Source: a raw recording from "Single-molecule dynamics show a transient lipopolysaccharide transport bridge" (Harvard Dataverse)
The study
The authors film single dye-labelled subunits (LptA, B, C, D or E) of the machine that carries LPS from the inner to the outer membrane of bacteria (inferred to be live Escherichia coli). Fast recordings are for tracking movement, slower ones for spot lifetimes; some other recordings use induced LptC variants or LpxC inhibition.

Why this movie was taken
It is one of many recordings made to collect tracks of each subunit; this one is of untreated cells. Grey spots are labelled LptC, the subunit anchored in the inner membrane; tag and dye are not stated ("3nm" in the file name may be a dye concentration, unsure). TIRF lights only the cell side next to the coverslip. Single panel, no cell outlines. 150 frames, 0.10 s apart, 0 to 14.9 s, the start of a 60 s recording; no stimulus. A spot-rich 30.7 µm square, 0.080 µm per pixel after 2x enlargement, lightly smoothed, static background subtracted, fixed contrast (brightest objects saturate), no bleach or drift correction. Spots may vanish by bleaching, blinking or leaving the lit zone; some may be dye on the glass. Brightness and spot counts cannot be compared between movies.

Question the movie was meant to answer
How do individual LptC molecules behave over time in untreated cells: do they move or stay in place, and how far and for how long?

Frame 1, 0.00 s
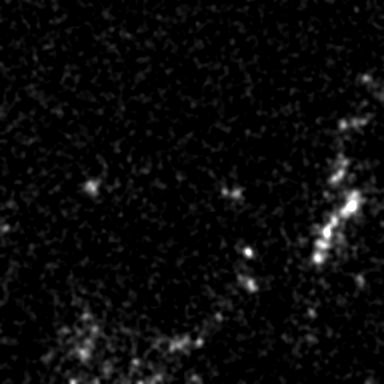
LptC sits in the inner membrane, held by a single helix beside the LptB2FG ATPase. In the established model, ATP hydrolysis by LptB drives LPS out of the membrane and onto LptC's periplasmic domain, which passes it to LptA. LptA links to LptDE in the outer membrane, completing a protein bridge across the periplasm. The movie tests how LptC divides its time between these states. LptC outside a bridge should wander in the fluid inner membrane, whereas LptC in a complete bridge should be nearly fixed, because outer-membrane proteins such as LptD barely diffuse.

At the start, labelled LptC lies in separate foci and in short rows. The brightest row is about 6 µm long and probably follows one long cell or two cells end to end, with several labelled molecules on the coverslip-facing membrane; its brightest foci may each contain more than one. A compact isolated focus nearby could be a single LptC held in place or dye on the glass. Fainter, ragged patches elsewhere could be LptC moving during the exposure, or several overlapping molecules. One frame cannot separate mobile from bridge-bound LptC; that depends on which foci keep their positions in the coming frames.

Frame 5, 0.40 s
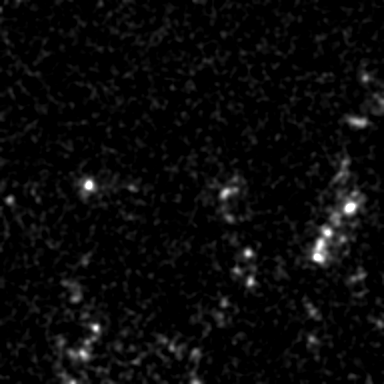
LptC already seems to fall into two behaviours: some molecules are held in place while others wander. In the bright row, the lower foci and the brightest upper one stay put within about the width of a spot for 0.4 s. A freely diffusing single-helix inner-membrane protein would typically cover a few tenths of a micrometre in that time, so these LptC are probably restrained, as expected if they are docked through LptA to LptDE. Their alignment along a likely cell makes dye on the glass less likely for the row than for the isolated focus, which also holds still.

Elsewhere, LptC signal changes shape from frame to frame, and the patch left of the row breaks up and re-forms, as wandering or overlapping molecules would. One broad, faint patch far from the row becomes a compact, brighter focus by 0.2 s and stays so to 0.4 s. Perhaps a mobile LptC was captured there, but a second molecule arriving or a dye unblinking could look the same.

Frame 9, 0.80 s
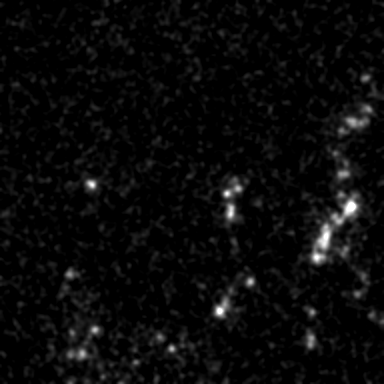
LptC in the row keeps the split between held and mobile molecules, but the held group is not uniform. The brightest upper focus and the one at the row's lower end have stayed within about a spot width for 0.8 s, strengthening the case that LptC there is restrained, probably in bridges to LptDE. Between them, two LptC foci are distinct until 0.7 s, when the lower has crept about 0.3 µm, then blur into one bar by 0.8 s. One may have come loose and moved during the exposure, though overlap with a passing molecule would look similar.

Beside the row's lower end, one LptC keeps its place within about 0.1 µm, while its neighbour, the focus that looked isolated at the start, fades in place and is gone by 0.8 s; bleaching or blinking explains that more simply than bridge disassembly. In the isolated group level with the row's upper end, one LptC gathers by 0.3 s and stays within about 0.2 µm, while other foci appear around it and up to about 2 µm away by 0.7–0.8 s. The group therefore holds several molecules, one of them apparently restrained. Faint signal beside the row keeps rearranging, as mobile LptC would.

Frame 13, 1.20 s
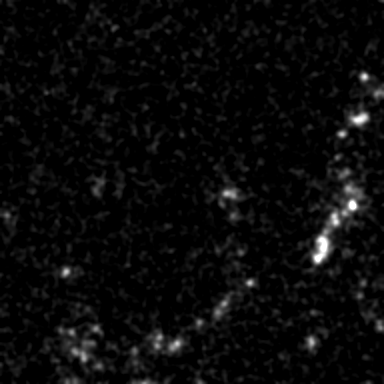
LptC in the bright row keeps its held and mobile molecules side by side. The upper focus and the lower-end focus have now stayed within about a spot width for 1.2 s, which further favours LptC restrained in bridges to LptDE. Between them, LptC signal spreads along the row at 0.9 s, gathers into a focus about 1.4 µm above the lower end at 1.0 s, then forms a bar reaching that end by 1.1 s. One membrane protein is unlikely to cover so much in 0.1 s, so several overlapping, probably mobile molecules explain it better.

In the lower group, one LptC dims at 1.0 s and returns at the same spot, as blinking in a held molecule would look. Its brighter neighbour fades to a faint streak.

The solitary LptC far from the row, probably the one that became compact at 0.2 s, dims over several frames into a broad patch. Release from a brief capture fits, but so does loss of dye signal; a single dye would normally bleach in one step.

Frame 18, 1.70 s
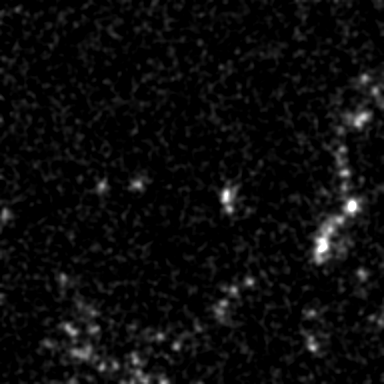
LptC in the bright row is still restrained at its upper focus, which has kept its place within about a spot width for 1.7 s. A second LptC focus appears about 1 µm beyond it at 1.3 s, fades by 1.5 s and is gone at 1.6 s. A mobile molecule pausing or passing, or a blinking one, would explain that. At the row's lower end, brightness shifts between two sites about 1 µm apart, so my earlier reading of one held LptC there was too simple. Two or more overlapping molecules, some moving or blinking, fit better.

Far from the row, one compact LptC creeps roughly 0.6 µm while dimming; the row's upper focus does not shift with it, which argues against stage drift.

The solitary LptC gives the clearest sign of wandering so far. Smeared and faint at 1.2–1.3 s, it is compact again by 1.4 s about 1 µm from where it sat until 1.1 s, and it stays near the new place to 1.7 s. With little other signal nearby, one LptC sliding through its membrane and slowing again is the simplest reading, though a second molecule could have lit up as the first went dark. Another focus appears about 3 µm away, too far for both to be one molecule.

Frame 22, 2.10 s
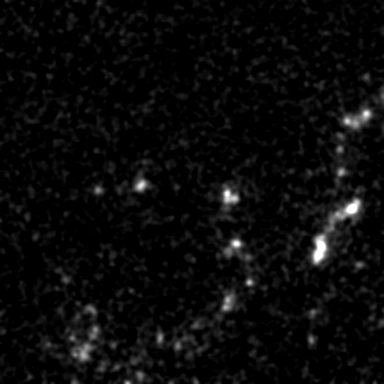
LptC at the row's upper focus remains restrained, while molecules elsewhere switch between compact and spread-out states. That focus stays within about a spot width to 2.1 s but lengthens along the row from 2.0 s, as if a second LptC had come alongside. The row's lower end stretches into a bar with two maxima, so it still looks like several molecules.

In the isolated group, two LptC foci about 1.2 µm apart stand out at 1.8 s. Both lie at sites already occupied by 0.8 s, so they are separate molecules. The lower one fades by 1.9 s; the upper one blurs at 2.0 s but is back at its site at 2.1 s, and has now held there for most of 1.8 s. A bridge to LptDE fits, as do several LptC sharing the site or dye on the glass.

Just below the group, faint, spread signal persists from 1.8 s and gathers into a bright focus at 2.1 s. The solitary LptC far from the row stays close to its new place but dims, while its neighbour more than 3 µm away broadens at 1.9–2.0 s and sharpens at 2.1 s. Brief slowing or capture by a bridge would explain such sharpening, but so would arrivals or blinking.

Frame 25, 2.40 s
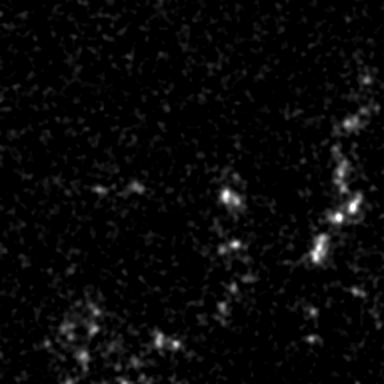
LptC between the two held ends of the bright row passes from a spread-out state to a compact one. At 2.1 s it is a faint band linking the ends. It gathers about 1.5 µm from the upper focus by 2.2 s, streaks at 2.3 s and is a bright, compact focus at 2.4 s. One mobile molecule slowing there, perhaps beginning to dock, fits this, but so do an arrival or an unblinking dye. It must stay put to count as captured. The upper focus has now kept its place for 2.4 s, and the lower bar persists with several maxima.

Below the isolated group, the focus that brightened at 2.1 s dims, then returns at the same site by 2.4 s, while a neighbour about 1 µm away brightens and fades. This suits flickering, held molecules as well as repeated capture. Beside the row's lower end, the LptC that had kept its place within about 0.1 µm since the start drops close to background by 2.4 s without moving, ending a hold of about 2.3 s; dye loss fits that better than undocking.

The solitary LptC, though dim, stays within about 0.2 µm from 1.9 to 2.4 s, so it now looks confined rather than mobile. Its neighbour spreads and briefly splits at 2.3 s, as wandering or overlapping molecules would.

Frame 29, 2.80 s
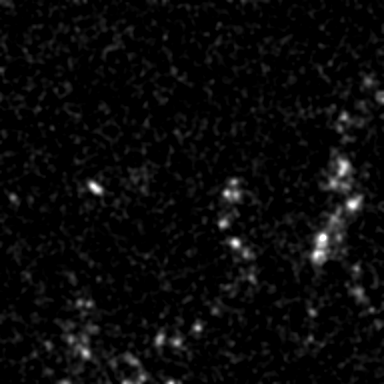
LptC in the bright row fails the capture test set at 2.4 s. The molecule that had become compact between the held ends holds its place at 2.5 s, stretches along the row by 2.6 s and fades into diffuse signal by 2.8 s. An LptC that paused briefly and moved off fits this better than a stable LptA–LptDE bridge, though dye loss amid passing molecules is possible. The upper focus has now held for 2.8 s, and the lower bar resolves into two LptC foci about 1.3 µm apart.

Below the isolated group, the flickering LptC keeps its site throughout, which favours a held molecule over repeated capture. Between them, another focus strengthens nearly in place from 2.6 s.

The solitary LptC sharpens again at 2.6 s near its previous site and stays within about a spot width to 2.8 s. Its neighbour was still visible at 2.5–2.6 s, so did not supply that signal. Repeated local pausing or a fluctuating, confined molecule fits.

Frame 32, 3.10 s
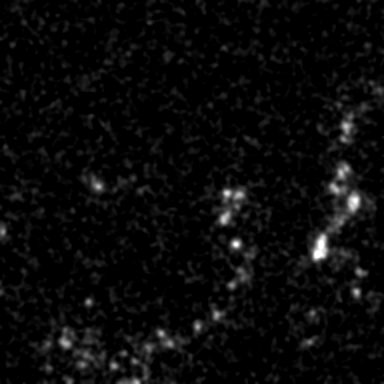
LptC between the held ends of the bright row again pauses without docking. Diffuse at 2.8 s, it gathers into a focus nearly 2 µm from the upper focus by 2.9 s, stays there at 3.0 s, then spreads into a faint band by 3.1 s. This is close to where LptC paused at 2.4 s, hinting at a weak docking site, perhaps an LptB2FG complex, although chance overlap of mobile molecules fits too. The upper focus holds to 3.1 s, and the two lower foci merge into one bar without leaving their stretch of membrane.

Below the isolated group, the flickering LptC dims, then brightens at the same site, strengthening the case for a held molecule. The one between creeps roughly 0.4 µm toward the group, so it is less firmly held than I suggested.

The solitary LptC dims abruptly at 2.9 s but stays at its site. A faint patch 2–3 µm away sharpens into a focus at 3.0 s and is gone by 3.1 s, as a second, mobile or blinking LptC would be.

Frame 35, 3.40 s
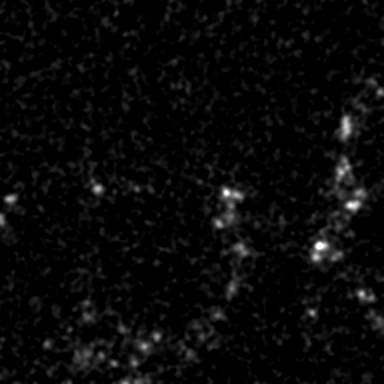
LptC at the bright row's upper end is more than one molecule. That focus stretches at 3.2 s, and by 3.3–3.4 s a bright focus sits about 0.3 µm from the old position, with a fainter one roughly 1 µm from it. One LptC could be restrained while a neighbour moves away, so a focus that persists for 3.4 s no longer means one molecule in a bridge. LptC between the ends stays a diffuse band and fades, with no stable capture. The lower bar separates by 3.4 s into two foci about 1 µm apart, with a third signal beside them.

My held-molecule reading of the flickering LptC now weakens: its compact focus dims at 3.2 s and is replaced by a broad patch displaced about 0.5 µm. Unbinding fits, as does dye loss exposing a mobile neighbour. The LptC above it reverses, moving about 0.6 µm away from the isolated group, as slow or confined wandering would.

The solitary LptC sharpens again at its site, supporting local confinement.

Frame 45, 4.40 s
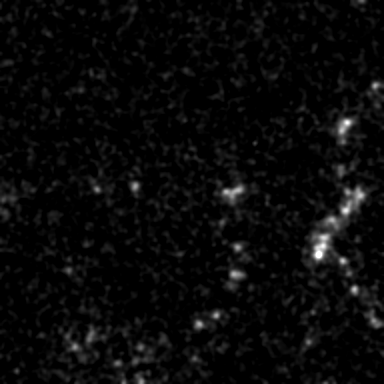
LptC at the bright row's upper end switches from held to spread out. Its compact focus lasts until about 3.8 s, broadens and dims by 3.9 s, and becomes a branched streak by 4.2–4.4 s. One restrained LptC coming loose, as when a bridge breaks, would fit, but so would its dye failing while mobile neighbours remain. At the lower end, the brightest LptC keeps its place until 4.1 s; by 4.4 s the peak lies about 0.7 µm away, near a second site already occupied at 3.6 s, so brightness may have passed between two molecules. Patchy LptC signal now links both ends, as several mobile molecules in one inner membrane could produce.

The steadiest LptC lies outside the row. The isolated group's main site has stayed occupied within about 0.2 µm since the first half-second, apart from brief blurs. In a string of foci farther down, one LptC has kept its place within about 0.1 µm in every frame since 3.1 s at fairly even brightness, as one restrained molecule would, though dye on the glass could look the same.

The flickering LptC vanishes at 3.9 s but returns near its site by 4.1 s, so I relied too much on unbinding at 3.4 s. The solitary LptC and its neighbour 3 µm away are both visible at 3.9 and 4.4 s, supporting two confined molecules.

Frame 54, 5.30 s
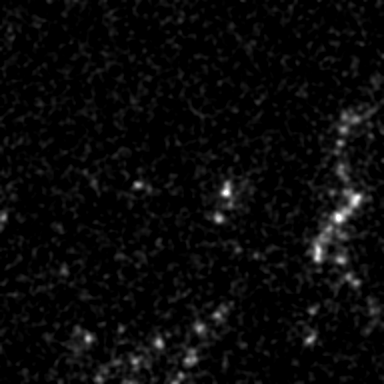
LptC in the bright row spreads until it lines almost the whole strip between the two ends, then partly gathers again. By 4.8 s it forms a nearly continuous band about 6 µm long, probably several mobile molecules along the membrane nearest the glass. The branched upper end sharpens, and by 5.3 s one focus sits near the old upper site with another about 2 µm below it. Reoccupation of that site fits repeated docking, but also passing molecules. The lower-end peak stays within about 0.5 µm until 5.2 s, then dims and elongates, so at least one LptC there is probably restrained.

The isolated group opens into a cluster about 1 µm across by 4.6–4.7 s, then narrows to a compact focus. Its main site keeps LptC nearly throughout while the others come and go around it, as mobile molecules passing a held one would.

The solitary LptC and its neighbour both go dark from about 4.8 to 5.0 s. Only the neighbour's site is clearly lit again by 5.3 s, so the solitary LptC may have bleached, blinked or moved off. The flickering LptC stays within about 0.1 µm from 4.2 to 4.8 s and then vanishes in place. The faint focus seen at 5.0 s lies about 2 µm away and is probably another molecule.

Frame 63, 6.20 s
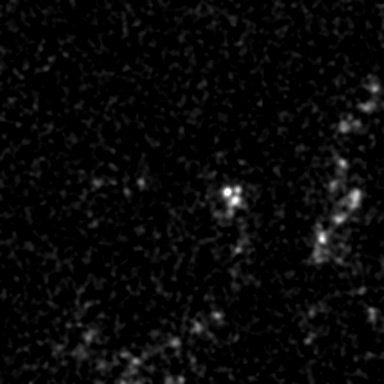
LptC in the bright row now shows a clearer hold. The focus about 2 µm below the upper site keeps its place within roughly 0.3 µm from 5.1 to 6.2 s, while its neighbours rearrange. It lies near where LptC paused at 2.4 and 2.9 s, so my view that nothing docks stably between the ends was premature. A bridge to LptDE probably holds LptC there, although different molecules could share the site. The upper site spreads into an arc by 5.6 s and refills at almost the same position by 5.8 s, which supports repeated docking or blinking more than random passage. At the lower end, the held focus breaks up by 5.8 s and brightness settles about 1.1 µm farther up, either one LptC relocating or a neighbour taking over.

Beside the row, a thin string of LptC that has shown in patches since about 4 s is most complete at 5.5–5.9 s and then fades. Its LptC nearest the row kept its place within about 0.3 µm from 4.0 to 5.4 s, so the string is probably another cell's edge with its own held and mobile molecules.

In the isolated group, one focus stays fixed throughout, now for about 6 s, and by 6.2 s three LptC foci lie within about 1 µm. Dye on glass remains possible for the fixed one.

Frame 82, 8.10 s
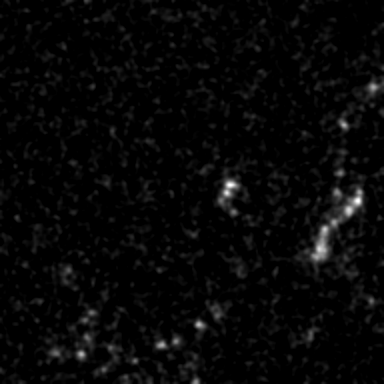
LptC nearly empties from the bright row's lower end and then returns. By 7.1–7.3 s only faint, diffuse LptC is left there and its signal falls to about half its usual level, while fixed LptC elsewhere stays as bright. By 7.5 s a bright focus is back; it keeps its place to 7.9 s and becomes a bar by 8.1 s. Dyes going dark and relighting, or molecules leaving the lit membrane and returning, would explain this better than several bridges breaking and re-forming together. The middle LptC has spread out by 6.5 s, so the hold I noted at 6.2 s lasted only just over a second; LptC gathers near that site again by 7.8 s. The upper site remains occupied.

Outside the row, restraint is longer. One LptC in the string below the isolated group keeps the site it has occupied since 3.1 s, within about 0.2 µm, until it gives way to a faint patch at 8.1 s. Beyond the row's upper end, another site stays occupied throughout. A free inner-membrane protein would probably have wandered away, so bridges to LptDE fit both.

The isolated group's fixed site also persists, now for about 8 s, while its neighbours rearrange. Its brightness varies, so several LptC may share it; dye on glass is still possible.

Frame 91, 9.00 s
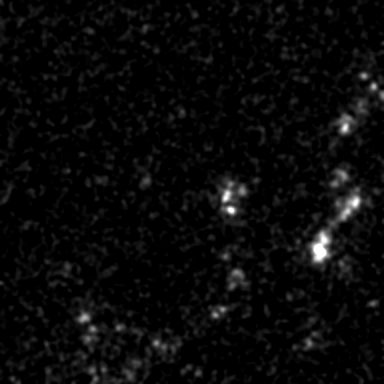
LptC collects and holds at the bright row's lower end. The bar there at 8.1 s tightens into a compact focus by 8.2 s, briefly shows two maxima at 8.4 s, and from 8.6 to 9.0 s brightens while staying within about 0.2 µm. Such brightness suggests several LptC sharing a site, perhaps in neighbouring bridges to LptDE, although unblinking dyes would also raise the signal. The middle of the row stays mobile: a focus at 8.7 s has smeared out by 8.8 s.

Beyond the row's upper end, LptC again occupies one site throughout, strengthening the case for restraint. In the string, LptC is compact again by 8.2 s at the site it has held since 3.1 s, so the release I suggested was flicker or very brief. It then shifts about 0.6 µm by 9.0 s, its first clear movement in more than 5 s, as a loosened LptC or a neighbour taking over would look.

Below the isolated group, LptC is sharp at 8.6 s but dim by 9.0 s, too brief for a stable bridge. The group's fixed site persists for almost the whole interval. A second site, roughly 1.5–2 µm away, nearly empties at 8.2–8.4 s, refills by 8.6 s and is bright at 9.0 s, as blinking or redocking would look.

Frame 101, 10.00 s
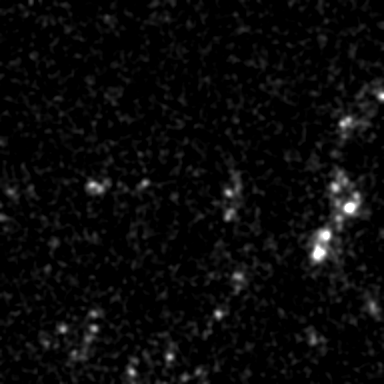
LptC in the isolated group lapses from its longest hold. The site occupied almost since the start fades by 9.3 s with no visible departure, after about 9 s within roughly 0.2 µm; LptC is back within about 0.4 µm by 10.0 s. Its brightness varied over that time, so several molecules probably shared or replaced one another there, in bridges or simply blinking. The lower focus, bright from 9.0 to 9.3 s, drops sharply at 9.4 s, more like dye loss than gradual release.

LptC at the bright row's lower end stays restrained: its brightest focus keeps its place within about 0.2 µm from 9.0 to 10.0 s, so the hold begun by 8.6 s now spans about 1.4 s. A second focus about 1.5 µm up the row is distinct by 10.0 s. In the upper part of the row, the bar of LptC gathers into a focus by 9.2 s that brightens without travelling until 10.0 s, as capture into a bridge would look; an unblinking dye or a second arrival fits too. In the string, one LptC is again close to its old site by 9.4 s.

Where the solitary LptC and its neighbour were seen before, two foci about 4 µm apart emerge by 9.5 s. The neighbour keeps its place, while the other slides about 0.8 µm from 9.4 to 9.9 s, as wandering LptC would, before signal reappears near its start at 10.0 s.

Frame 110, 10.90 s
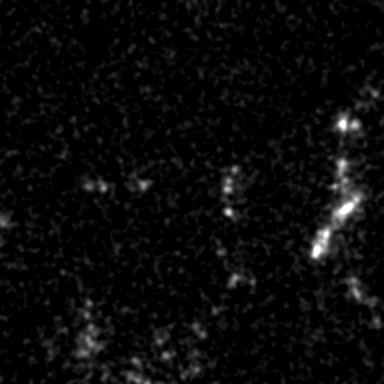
LptC in the upper part of the bright row becomes more crowded. Its brightest focus keeps its place within about 0.1 µm until 10.6 s, a hold of roughly 1.4 s since 9.2 s, then lengthens into a bar about 2 µm long by 10.8–10.9 s. The bar's peak stays within about 0.3 µm of the old site, so other LptC joining one that is still held explains it better than release, though a single molecule cannot be followed inside the bar. At the lower end, the two foci merge and separate, yet the lowest stays within about 0.3 µm, extending that hold to 2.3 s.

Beyond the row's upper end, the occupied site persists and a second LptC focus sharpens about 1 µm away by 10.8 s, as capture or unblinking would look. Faint LptC signal now links this region to the row.

In the isolated group, the lower site stays occupied at reduced brightness and brightens again by 10.9 s, so flicker of held LptC fits better than loss and rebinding. Near the group's former fixed site, LptC stays within about 0.3 µm from 10.2 to 10.8 s, then dims. The string focus fades by 10.4 s, about 7 s after LptC settled there; dye loss or release would both fit.

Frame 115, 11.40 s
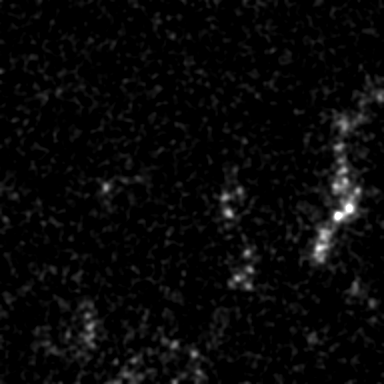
LptC in the upper part of the bright row proves to be at least two molecules, which the 10.9 s bar left open. The bar narrows and then resolves by 11.3 s into two foci about 1.1 µm apart, both unmoved at 11.4 s. One may be the LptC held since 9.2 s, with a second captured or unblinking beside it; 0.1 s is too short to call the newcomer docked.

Elsewhere the balance tips toward looser LptC. At the lower end, the compact focus dims from 11.1 s and is a ragged patch by 11.2 s, ending a hold of roughly 2.5 s. Beyond the row's upper end, the paired foci fade from 11.2 s into diffuse signal that joins the row by 11.4 s. Release from LptDE bridges fits both, but so would dyes failing among mobile neighbours.

In the isolated group, the lower LptC stays within about 0.2 µm while signal above it rearranges. Below, spread LptC gathers into several foci by 11.4 s, too recently to be called held.

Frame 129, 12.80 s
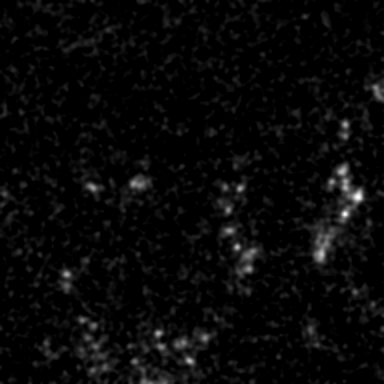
LptC returns to the bright row's lower end so quickly that the release I suggested at 11.4 s looks too strong; flicker or rapid redocking fits better. Bright signal refills the ragged patch by 11.6 s, then resolves by 12.1 s into two foci about 1 µm apart. The upper LptC keeps its place to 12.5 s but is diffuse by 12.6 s, while the lower one stays until it dims at 12.8 s. These are at least two restrained molecules ending their holds at different times, by undocking or dye loss.

Of the pair resolved at 11.3 s, the lower LptC stays within about 0.2 µm to 12.1 s, so it now qualifies as held, then fades by 12.6 s. It sits where LptC also held at 5.1–6.2 s, so this stretch seems to capture LptC repeatedly. Another LptC brightens about 1.4 µm from the pair at 12.3 s, streaks, and sharpens again at 12.8 s, as a briefly pausing molecule would.

In the isolated group, LptC forms a string about 3.4 µm long by 11.9 s, suggesting a cell's side; its lower site persists throughout, at varying brightness.

Far from the row, the LptC on the neighbour's side leaves its place and slides about 0.7 µm between 12.4 and 12.8 s, with little other signal nearby. This is what LptC outside a bridge should do.

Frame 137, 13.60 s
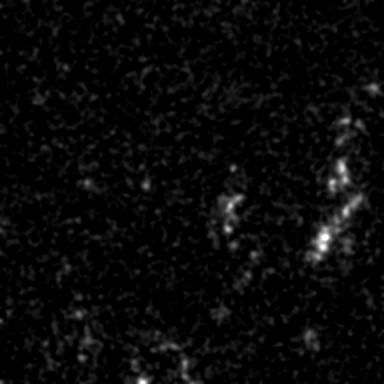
LptC returns to the bright row's lower end at two neighbouring sites, so the paired dimming by 12.8 s was again not a lasting loss. Two maxima about 1 µm apart emerge by 12.9 s and brighten strongly to 13.1–13.2 s. The upper one stays within about 0.4 µm to 13.6 s, dimming only slightly at 13.5 s when it becomes part of an uneven bar. Such fast recovery suits blinking of several held LptC better than repeated bridge disassembly, though redocking remains possible.

Farther up the row, one LptC keeps its place within about 0.3 µm throughout these 0.8 s, as one restrained in a bridge would. The pausing molecule above it loses its compact focus by 13.1 s; signal then flickers there, so it never qualified as docked.

Below the isolated group, LptC holds nearly still from 13.1 to 13.5 s, then drops within 0.1 s to a faint remnant at the same place, more like dye loss than undocking.

Far from the row, the sliding LptC travels on for about 0.5 µm to 13.0 s, making roughly 1.2 µm in 0.6 s, then stays within about 0.2 µm until 13.4 s, as slowing or brief capture would look. A second LptC appears about 1 µm from it at 13.2 s, close to where the first began. Dim foci remain at 13.6 s.

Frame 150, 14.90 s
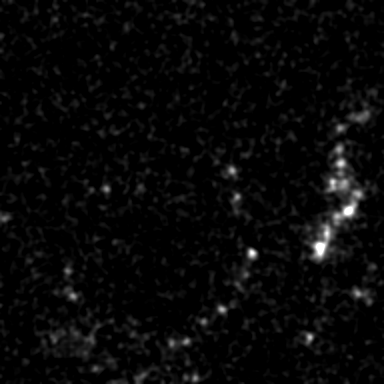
LptC ends the movie with both firm holds and flickering ones. In the bright row, the LptC already restrained farther up brightens from 14.0 s and still sits within about 0.3 µm of its 14.0 s position at 14.9 s; a shift of about 0.4 µm at 13.7–13.8 s leaves open whether one molecule has held there for 2 s. A companion about 1.3 µm up-row also stays. At the lower end, LptC dims by 14.0 s, fills a bright bar by 14.5 s and is compact again by 14.7 s, as several flickering or redocking molecules would.

Steadier LptC lies just beyond the row's upper end, where two foci about 1 µm apart have kept their places within about 0.1–0.2 µm, with short lapses, since roughly 10 and 11.5 s. Bridges to LptDE would fit such holds. Farther out, LptC is sharp again at 14.5–14.7 s at the site occupied for much of the movie but faint at 14.9 s, as blinking would look.

Below the isolated group, LptC reappears at its earlier site by 14.9 s, favouring blinking or redocking. The group's lower site is empty by 14.6 s. Far from the row, the solitary LptC's place gives way to signal about 1.3 µm off, as wandering or exchange would look.

Overall, restraint lasts from about a second to roughly 9 s at the same site. Dye loss can cut these times short, and molecules sharing or replacing one another at a site can lengthen them.

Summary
LptC is anchored in the inner membrane beside LptB2FG. In the established model it takes LPS that LptB's ATP hydrolysis has pushed out of the membrane and passes it to LptA, which joins LptDE in the outer membrane. LptC in a complete bridge should barely move, while free LptC should wander. Both behaviours appear. The longest holds lie outside the bright row: one site in the isolated group stays occupied within about 0.2 µm from the first half-second to 9.1 s, and one LptC in the string stays within about 0.1 µm in every frame from 3.1 to 8.4 s. In the row, LptC holds at the upper end from 0 to about 3.8 s, between the ends at 5.1–6.4 s, at the lower end at 8.6–11.1 s and in the upper part at 9.2–11.7 s, usually with several molecules involved. The row's lower end nearly empties at 7.1–7.3 s and refills by 7.5 s. Lost foci often return near the same place. Signal dips around 7–8 s and recovers, but there is no lasting trend, as expected for untreated cells.

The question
LptC does both. Some molecules stay within 0.1–0.3 µm for one to several seconds; one beside the row's lower end holds for 2.3 s before going dark in place. Stays of 2 s or more within about 0.25 µm occur roughly four times as often as when the order of frames is scrambled, so they are not just chance overlap. Others move: the solitary LptC shifts about 1 µm between 1.1 and 1.4 s, and a molecule near it travels about 1.2 µm in 0.6 s (12.4–13.0 s). The movie answers this partly. Range and lifetime remain uncertain in crowded places: dye loss shortens apparent holds, while molecules sharing a site lengthen them. A hold is also not proof of a bridge, since LptA and LptDE are unlabelled. Single-helix TonB is confined to a radius of about 0.27 µm in the inner membrane (PMC5147803), although an outer-membrane partner can indeed pin an inner-membrane protein (PMC5852019). One steady spot away from the LptC tracks vanishes in a single step at about 6.8 s, as dye on glass would. Sparser labelling, cell outlines and an unlabelled-cell control would help.

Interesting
LptC reoccupies the same places in the row. The upper site is filled at 0, 2.1, 10.0 and 14.9 s within about 0.5 µm, and a site between the ends at 2.4, 5.3, 7.8 and 11.4 s within about 0.4 µm. Long-lived LptDE anchors could recruit LptC repeatedly; blinking or several nearby sites also fit. Recurrence is fairly certain, its cause is not. Two-colour imaging with LptD, or LptD depletion, would test it.

At that middle site, stays range from about 0.4 s (2.2–2.6 s) to just over a second (5.1–6.4 and 11.2–12.4 s). Short stays might reflect weak contact with LptB2FG or LptA before a full bridge forms. My confidence is low, because several molecules pass there. Sparse labelling, faster frames and an LptC variant unable to bind LptA would separate these.

The foci 3–4 µm apart away from the row wander along two separate strips, each about 2 µm long, with a dark gap between them. That is close to the length of single cells in a similar recording, so they are more likely two cells end to end than opposite ends of one. LptC may then explore most of its own cell's length when free. Cell outlines or a membrane stain, with positions pooled over many cells, would test it.

